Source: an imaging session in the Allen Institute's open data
# A motor cortex neuron that bursts again when the spout is slow to come

For nearly twelve minutes, in three runs, one neuron near the surface of a mouse's motor cortex controlled the approach of a water spout. The spout arrived on every trial, and performance did not improve. The neuron already responded when a trial began, and that response alone often brought the spout in.

The surprise came on trials in which this first response was weak. While the spout was still on its way, the neuron often burst again a few seconds later, and this late activity grew over the session. Once the spout had arrived, the neuron usually fell quiet, whether the mouse drank at once or waited many seconds. Its activity belonged to the interval between the spout's departure and its return. Two other cells became more active with the drink.

## The cells and the task

The recording follows twelve hand-picked cells in primary motor cortex, 125 micrometres deep, in the upper part of layer 2/3. The mouse, a female nearly seven months old, expressed the calcium indicator GCaMP6m in excitatory neurons. Activity is given here as the percentage rise in a cell's fluorescence relative to its resting level. It reflects bouts of firing and does not resolve single spikes.

Each trial began with the spout being pulled away, followed 0.18 seconds later by a tone. Whenever one chosen cell, the conditioned neuron, was brighter than a threshold, a motor stepped the spout back towards the mouth, faster for brighter signals. About ten steps covered the 6 millimetres to the reward position. The mouse had ten seconds to get it there, and a lick then released water. The motor followed the neuron with a steady delay of about 0.7 seconds, and followed no other recorded cell so closely.

In published work on this task, mice raise the conditioned neuron's activity within tens of trials, mainly late in the trial, while most neighbours change little. The experimenters there deliberately chose neurons that responded weakly to the start of a trial, so that there was something to learn (Daie and colleagues, 2026, preprint).

This session was gentler. After six trials under the neuron's sole control came 27 imaged assisted trials, in which the rig added five free steps per second, enough to deliver the spout in two seconds. The help was then withdrawn for the last 31. These settings, and a free drop of water on the first trial, suggest an animal early in training, although its training history is not recorded.

## 1. The start response was there from the outset and did not grow

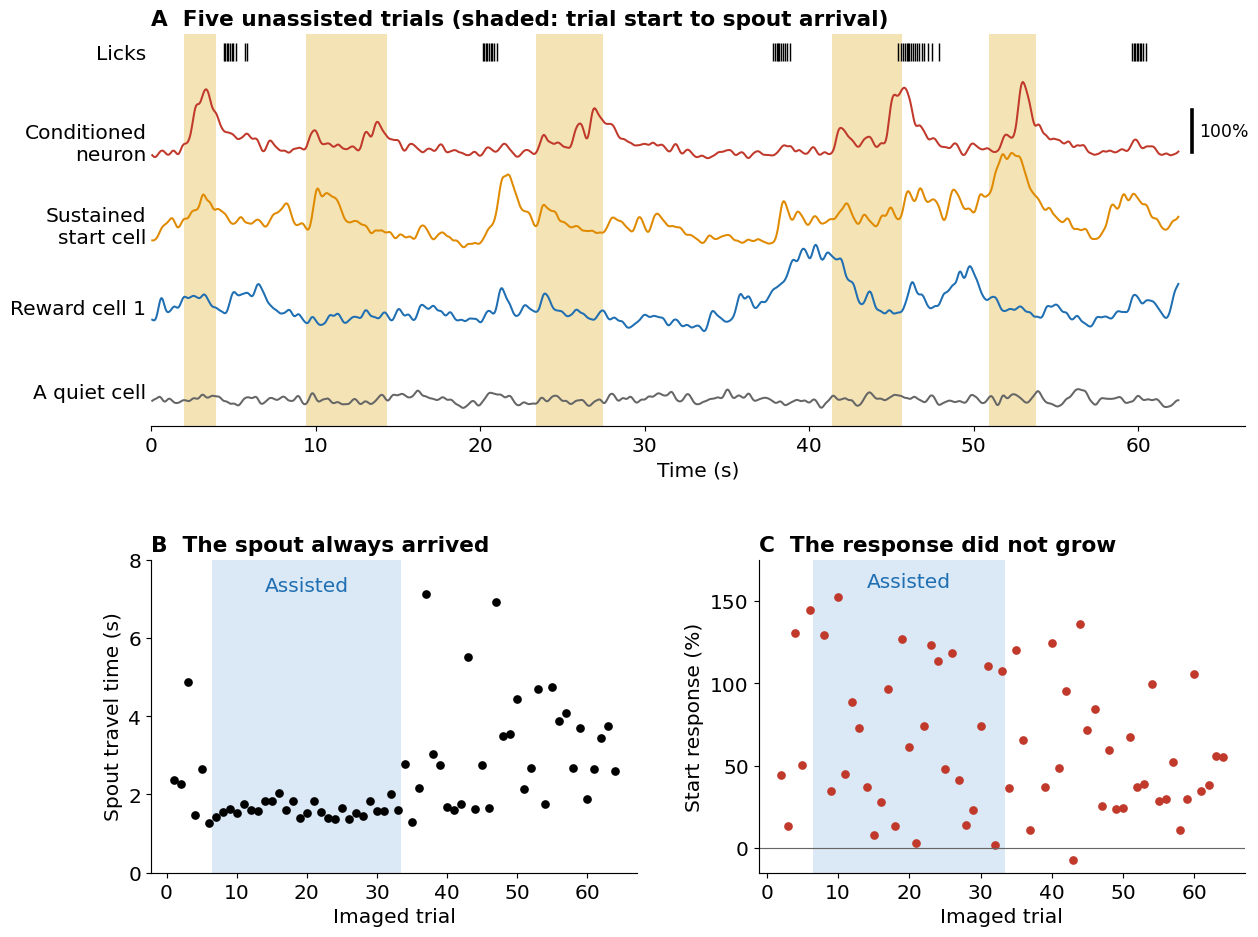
The conditioned neuron rose after the start of 60 of the 61 trials with a measurable baseline, and beyond its usual idle fluctuations on 52 (panels A and C above). This start response, the rise between 0.3 and 1.3 seconds into the trial, averaged 62%. It was very uneven in size: the weakest tenth of trials fell below 13% and the strongest tenth exceeded 124%. Without assistance, larger responses brought the spout sooner (rank correlation with travel time, −0.81), as the wiring of the task requires.

The spout arrived within the time limit on all 64 imaged trials (panel B). Its median travel time was 2.3 seconds in the first six trials, 1.6 seconds with assistance and 2.8 seconds afterwards. The neuron did not enlarge its start response to make up for the lost help. The response averaged 67% with assistance and 55% after it, a difference within chance. Across the session it tended, if anything, to shrink (rank correlation with trial number, −0.18; p = 0.16). None of the other eleven cells showed a significant trend in the same measure.

The perfect score also flatters the neuron. The threshold lay so close to rest that a third of the readings crossed it even during idle waiting. These fluctuations, largely measurement noise, produced 0.9 motor commands per second, against 3.2 during unassisted travel. They would have completed a trial in every ten-second stretch of one long early wait, and in about a fifth of such stretches in the last two. The neuron's real contribution was to turn a marginal journey of some ten seconds into a reliable one of about three.

The start response probably did not grow because nothing demanded it. A ready-made response and a low threshold left no failures to correct. The session was also short.

## 2. The start of a trial recruits a few cells in quick succession

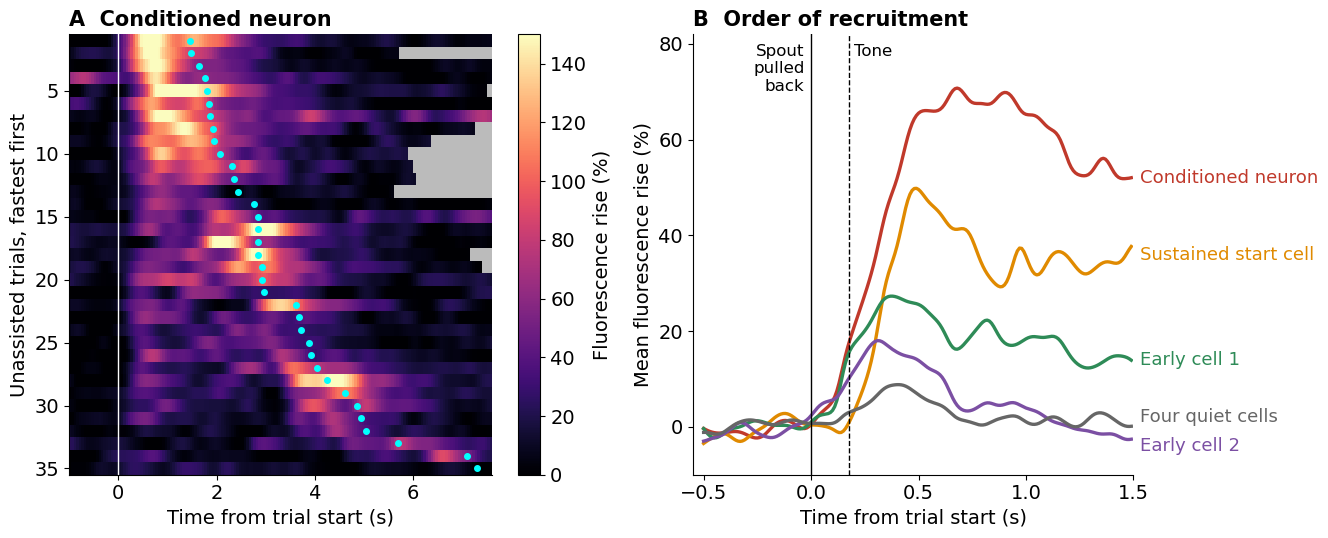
Panel A shows the conditioned neuron on unassisted trials, with dots marking the spout's arrival and grey covering the following trial. The response begins at nearly the same moment each time, whatever its eventual size. There was no ramp beforehand, but the start was only loosely predictable, coming 3 to 11 seconds after the last reward, once the neuron had fallen quiet.

Ten of the twelve cells brightened between 0.2 and 0.6 seconds after the start, more than at randomly shifted times. That count overstates recruitment. Even the four quietest cells rose by 5 to 9%, probably because every measurement includes light from surrounding axons and dendrites. Only four cells rose clearly above this shared background. The pattern of response sizes across cells was nearly identical in the earlier and later parts of the session (correlation 0.94).

The four had different time courses (panel B). Two early cells reached half their peak about 0.2 seconds after the spout was pulled back, and one of them had faded again within a second. The conditioned neuron set off at about the same time but kept climbing, reaching half height at 0.29 seconds. A fourth, the sustained start cell, began later, reached half height at 0.33 seconds and stayed elevated for several seconds. Its lag behind the early cells is robust, whereas differences of a twentieth of a second are below the resolution of the recording.

Brain movement does not account for the response. Allowing for measured motion reduced the conditioned neuron's initial rise only from 47% to 44%, and subtracting the shared background left 41%. Nor is the response a rebound from the enforced quiet before each trial. Equally quiet moments during idle waiting were followed by a rise of just 1%.

The more active the other eleven cells were in the second before a trial, the less active the conditioned neuron was after it began (rank correlation −0.38; p = 0.003). This was an exploratory observation, but it would fit a startling or alerting event having more effect on a settled animal.

A brief input from outside the local circuit is the likeliest trigger. In a neighbouring motor area, an auditory go cue is known to reach cortex rapidly through the midbrain and thalamus (Inagaki and colleagues, 2022). Here the first clear rise came just after the tone; the curves climb earlier partly because they are smoothed across a gap in the readings. The departing spout and the tone always came together, so either could be the trigger.

## 3. The neuron bursts again while the spout is still away

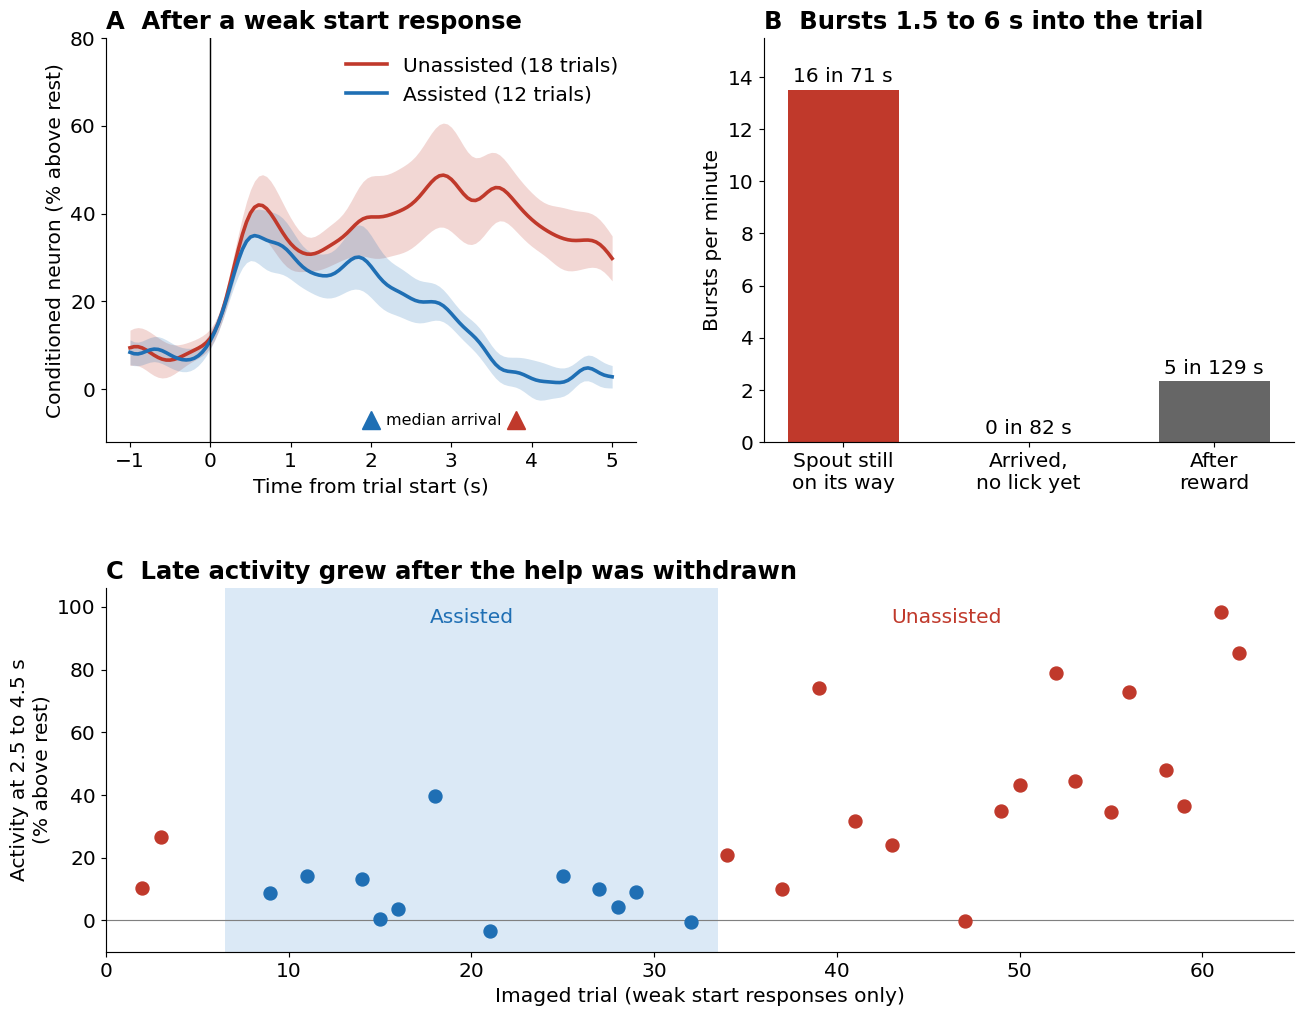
Among trials with a weaker than median start response, 12 were assisted and 18 were not. The neuron began alike in the two groups, with responses of 25% and 28%. But the spout's journey took a median of 1.8 seconds in the first group and 3.6 seconds in the second.

The neuron's activity then diverged (panel A, where shading shows the standard error). Between 2.5 and 4.5 seconds, it stood 42% above rest on unassisted trials and only 9% above rest on assisted ones (p < 0.001). A fresh burst, meaning a rise of about 40% or more within roughly half a second, came between two and five seconds on 9 of the 18 unassisted trials. It came on none of the 12 assisted trials. However, most unassisted trials came later in the session, and allowing for trial order halved the gap to 16 percentage points (p = 0.13).

The firmer evidence lies in when the bursts came (panel B). Between 1.5 and 6 seconds into a trial, the neuron produced 16 bursts in 71 seconds of time with the spout still travelling. It produced none in 82 seconds with the spout in place but not yet licked, and five in 129 seconds after reward. Drinking was therefore not needed to silence it. The pattern held within the unassisted trials alone, with 15 bursts in 62 seconds before arrival and two in 103 seconds after it, even when equal times into the trial were compared (p = 0.002).

Because bursts move the spout, they are bound to cluster just before its arrival. That does not explain why they should cease afterwards. Exhaustion of the cell is an unlikely explanation too, since it stayed quiet on assisted trials when it had barely fired.

The late bursts were not simple repeats of the start response. The sustained start cell, which jumped by about 40% at trial onset, gained only 1% with them, although it was already some 60% above rest. Three weakly active cells rose by 14 to 22%, but these also brighten at trial onset. A separate source of drive is thus possible but unproven.

What drives the late bursts is a guess. The mouse may make a movement, such as a reach or a shift of posture, when the spout fails to come, and this neuron may take part in it. Movement-related activity is widespread in the mouse brain and is stronger in motor-associated regions (Wang and colleagues, 2025). Alternatively, the stepping spout may keep stimulating the whiskers or ears, exciting the neuron that moves it; in the published task, a pole on the spout gives the whiskers just such feedback. Late bursts began anywhere from one to nine steps into the journey, which argues against a trigger at one fixed position. The bursts had the effect of a second attempt. Without video, they cannot be shown to be one.

## 4. The late activity grew after the help was withdrawn

Across the 18 unassisted trials with a weak start, activity between 2.5 and 4.5 seconds climbed with trial number (panel C above; rank correlation 0.72, p = 0.001, an exploratory result). It averaged 26% above rest on the first nine and 60% on the last nine, and the number with a fresh burst rose from two to seven. The start response stayed much the same, at 26% and 30%. None of the other eleven cells showed the trend, and it survived subtraction of the shared background.

A change confined to the conditioned neuron and to the later part of the trial resembles the learning described by Daie and colleagues. Yet it brought the spout no sooner: median travel took 3.5 seconds on the first nine trials and 3.7 on the last nine. The mouse also licked less as the session went on, so waning thirst may have shifted an existing action later in the trial. Early learning is plausible but not established.

## 5. Drinking engages different cells

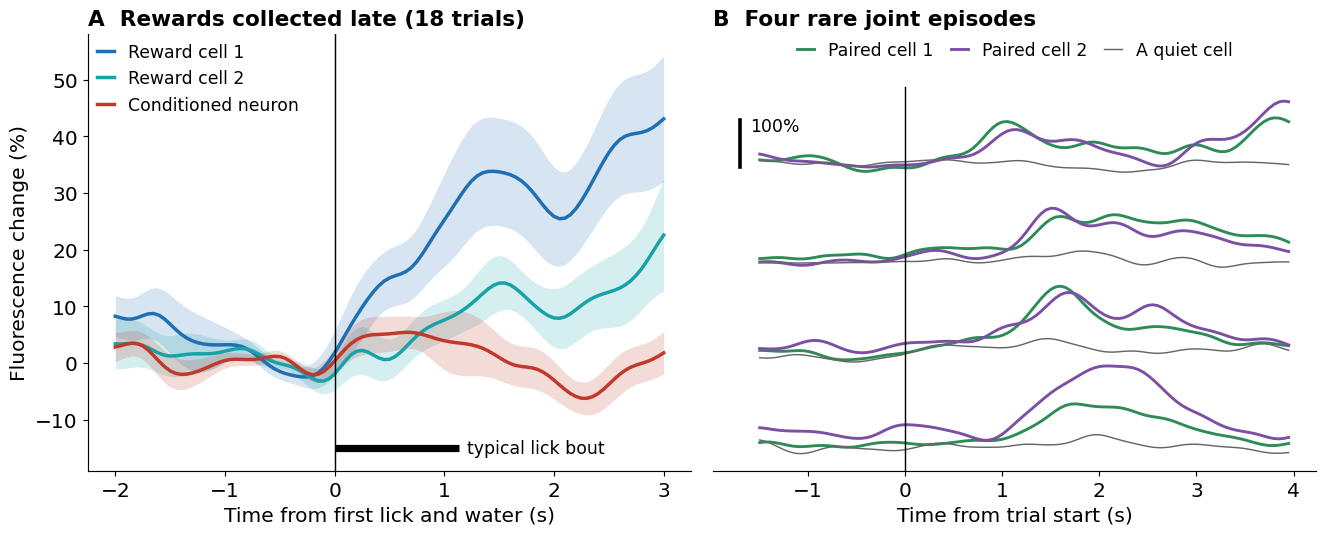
The mouse did not always collect promptly what the neuron had earned. Of 57 rewards with dependable lick records, 39 were taken a median of 0.2 seconds after the spout arrived. The other 18 waited a median of 6.3 seconds, and one waited 40. The conditioned neuron's start response was smaller on these slow trials, 41% against 71% (p = 0.02), so it may partly reflect the mouse's engagement.

The delays separate drinking from everything that happens at trial onset (panel A). When the mouse finally licked, the conditioned neuron changed by only 5% in the first second and by −1% over the next two. Neither change was significant. Licking and water are therefore poor drivers of this cell, even though its fading signal overlaps the reward on fast trials.

Two other cells behaved differently. One rose by 33% between one and three seconds after the first lick, increasing on 15 of the 18 trials (p < 0.001). The other rose by 12% (p = 0.02). Both effects survived allowance for brain motion and recurred on the promptly collected trials. Lick bouts on the delayed trials typically lasted only 1.1 seconds, yet both signals were still raised at three seconds. Neither cell joined the start response. Instead they fell, by 10% and 16%, about two seconds into the next trial, although only the second did so reliably.

These reward cells are thus most active between trials, when the conditioned neuron is quiet. Their slow course fits swallowing, further mouth or paw movements, or a lingering signal of outcome better than it fits individual licks. Their decline in the next trial need not involve inhibition, since the indicator would fade in this way if their input simply stopped.

## 6. Activity is concentrated in a few cells, and waiting quiets them

Three cells carried most of the large signals. The sustained start cell and the stronger reward cell each spent 30% of the recording more than 50% above rest, and the conditioned neuron spent 15%. The second reward cell spent 7%, and each of the other eight less than 4%. Since the cells were chosen by hand, an unbiased sample might be sparser still.

The conditioned neuron produced 72 bursts, about six a minute. The median burst nearly doubled its fluorescence, and after the spout arrived the signal decayed with a time constant of about 1.4 seconds. Sixty-two of the bursts fell at trial onset or during the spout's travel, which together made up only a quarter of the recording.

The long waits give about three minutes with no cue, no spout movement and no recorded licking. In that time the conditioned neuron produced just one large burst. Its mean level fell from 30% above rest at other times to 6%, and that of the sustained start cell from 42% to 18%. On average 0.5 of the twelve cells were strongly active at any idle moment, against 1.6 at the start of a trial. The conditioned neuron appears to need an event or an action to drive it.

## 7. Cells tend to keep their partners when the task pauses

Although activity fell during the waits, much of its organisation persisted. The median correlation between two cells was 0.23 during waiting and 0.19 at other times. Pairs that fluctuated together in the task also did so at rest: across the 66 pairs, the two patterns correlated at 0.74, far beyond chance.

The sustained start cell and one of the early cells were among the conditioned neuron's closest partners in both states. The two reward cells were also coupled during the waits (correlation 0.39), when no reward was being taken. Shared background light contributes to these figures, but among the eight more active cells the similarity between states was still 0.62 after allowing for it, or about 0.45 without the most tightly coupled pair.

Trial events therefore seem to recruit groupings that exist without them. Common inputs or local connections could hold these groups together. So could small unrecorded movements that occur in both states.

## 8. Two nearly silent cells share rare, large episodes

The most tightly coupled pair had little part in the ordinary trial. Each was strongly active for only about 3% of the recording, but they were active together 16 times more often than independent cells would be. Their correlation was 0.62.

Nearly all their joint activity came in five episodes lasting roughly two to six seconds. Four began 0.9 to 1.3 seconds after a trial started, well behind the usual start response (panel B of the last figure). The sustained start cell more than doubled its fluorescence in all five, as it did on about four trials in ten overall.

The two are unlikely to be one cell measured twice. Their frame-to-frame noise was hardly more alike than that of a typical pair (0.12 against 0.10), and their relative sizes varied between episodes. Their correlation remained 0.58 after allowing for motion and background. A reasonable guess is that they belong to a group serving an occasional vigorous movement.

## What this session adds

In this one mouse, a few superficial motor cortex cells divided a simple task into its onset, the wait for the spout and the aftermath of drinking. The interface was attached to a neuron that covered the first two. The spout always arrived, without any strengthening of that neuron's start response. Its later bursts came mostly while the spout was still away, and became more prominent once the rig stopped helping. If they reflect something the animal does when a reward is overdue, they may be the raw material of learning. That remains a hypothesis.

